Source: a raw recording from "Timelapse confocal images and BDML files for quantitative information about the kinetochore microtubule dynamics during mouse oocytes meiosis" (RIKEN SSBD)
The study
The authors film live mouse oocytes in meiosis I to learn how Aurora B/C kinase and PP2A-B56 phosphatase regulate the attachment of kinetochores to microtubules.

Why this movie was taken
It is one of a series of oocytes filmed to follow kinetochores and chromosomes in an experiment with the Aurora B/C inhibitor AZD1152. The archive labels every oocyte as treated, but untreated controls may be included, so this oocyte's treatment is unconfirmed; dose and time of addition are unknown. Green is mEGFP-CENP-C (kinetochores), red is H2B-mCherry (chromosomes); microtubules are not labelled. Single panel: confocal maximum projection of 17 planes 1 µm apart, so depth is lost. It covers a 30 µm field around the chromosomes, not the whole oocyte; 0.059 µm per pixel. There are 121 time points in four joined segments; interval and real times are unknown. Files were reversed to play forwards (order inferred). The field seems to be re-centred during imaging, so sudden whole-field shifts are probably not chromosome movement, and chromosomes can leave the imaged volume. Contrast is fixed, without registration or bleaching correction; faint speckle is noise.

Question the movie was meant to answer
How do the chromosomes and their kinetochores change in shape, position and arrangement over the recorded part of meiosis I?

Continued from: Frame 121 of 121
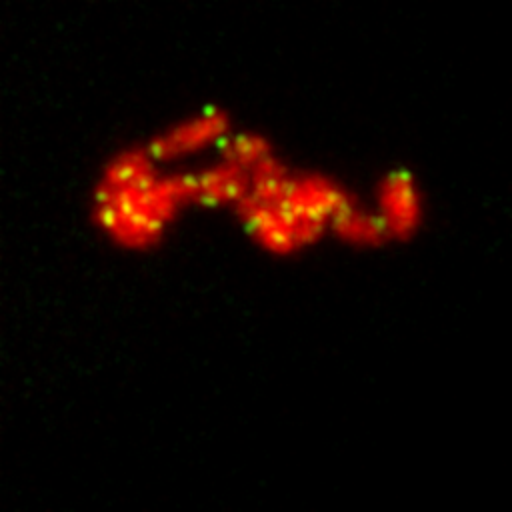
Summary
A mouse oocyte must turn diffuse prophase chromatin into compact bivalents, then attach homologous kinetochores to opposite spindle poles. Here, chromatin first surrounded a probable nucleolus, and a few CENP-C foci suggested clustered centromeres (frame 1). The chromatin shell collapsed around frames 7–9, probably at nuclear envelope breakdown, and separate bivalents emerged by frames 19–43, with nearly forty foci, as expected for 20 bivalents. They spread around open centres with kinetochores inward and chromatin outward, as expected if early microtubules push arms out while gathering kinetochores. From about frames 52–68, some bivalents stretched with kinetochores at opposite ends, but they also turned and shortened again, so bipolar attachments were probably forming and failing. By frame 79, seven elongated bivalents shared an approximate axis, while others kept both kinetochores on one side and some travelled far. From frame 82 the left part of the set was often outside the field. The bivalents gathered into bundles (frames 94–109) and one array with clusters at both ends (frames 114–119), which contracted by frame 121. No metaphase plate or clean homologue separation was seen. Real times are unknown.

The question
The movie answers this partly. Shape changes are clear: diffuse chromatin becomes compact bivalents (frames 1–43), and some then become thin bars as their kinetochores separate (frames 52–79). Arrangement changes from inward-facing kinetochores around open centres (frames 43–54), through scattered bivalents roughly aligned on an axis (frame 79), to a crowded array without clean segregation (frame 121). Individual paths are less certain because of crowding, projection, re-centring and chromosomes leaving view, above all in frames 82–117. Attachment states are inferred, since microtubules are unlabelled and tilt can mimic relaxation. Of three other oocytes in this series, one formed a plate and parted two groups cleanly, whereas two ended, like this one, with an elongated array drawing back together. Their treatments are equally unconfirmed, so the movie cannot show whether Aurora B/C inhibition caused the missing plate.

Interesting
1. One-sided bivalents travelled about 7–15 µm, often kinetochores first and past stretched neighbours (frames 68–94). Motors may carry them along neighbouring fibres before bipolar attachment. Movement is fairly certain, though some identities are not; mechanism is speculative. Label microtubules, track in 3D, and inhibit dynein or CENP-E.

2. Two stretched bivalents collapsed by frame 99. The U-shaped one, followed almost without a break, went from about 1 µm between foci (frame 69) to 4.4 µm (frame 94) and back below 2 µm. The C-shaped one, probably the same before and after leaving view in frames 82–91, fell from nearly 6 to under 1 µm. One attachment probably released in each, implying some remained reversible whatever the treatment. Confidence is moderate, since tilt could exaggerate the closure. Test with 3D distances, cold-stable fibre staining and acute Aurora B/C inhibition in verified oocytes.

3. The final array shortened from about 27.5 to 20 µm (frames 118–121) without clean segregation. The spindle may have collapsed, the array turned into depth, or a division failed and recoiled, as reported when Aurora B and C are both disrupted (PMC3937256). The shortening in projection is clear; its cause is uncertain. Film microtubules, poles and the cell surface in 3D, with securin or cyclin B1 reporters to test for anaphase onset.

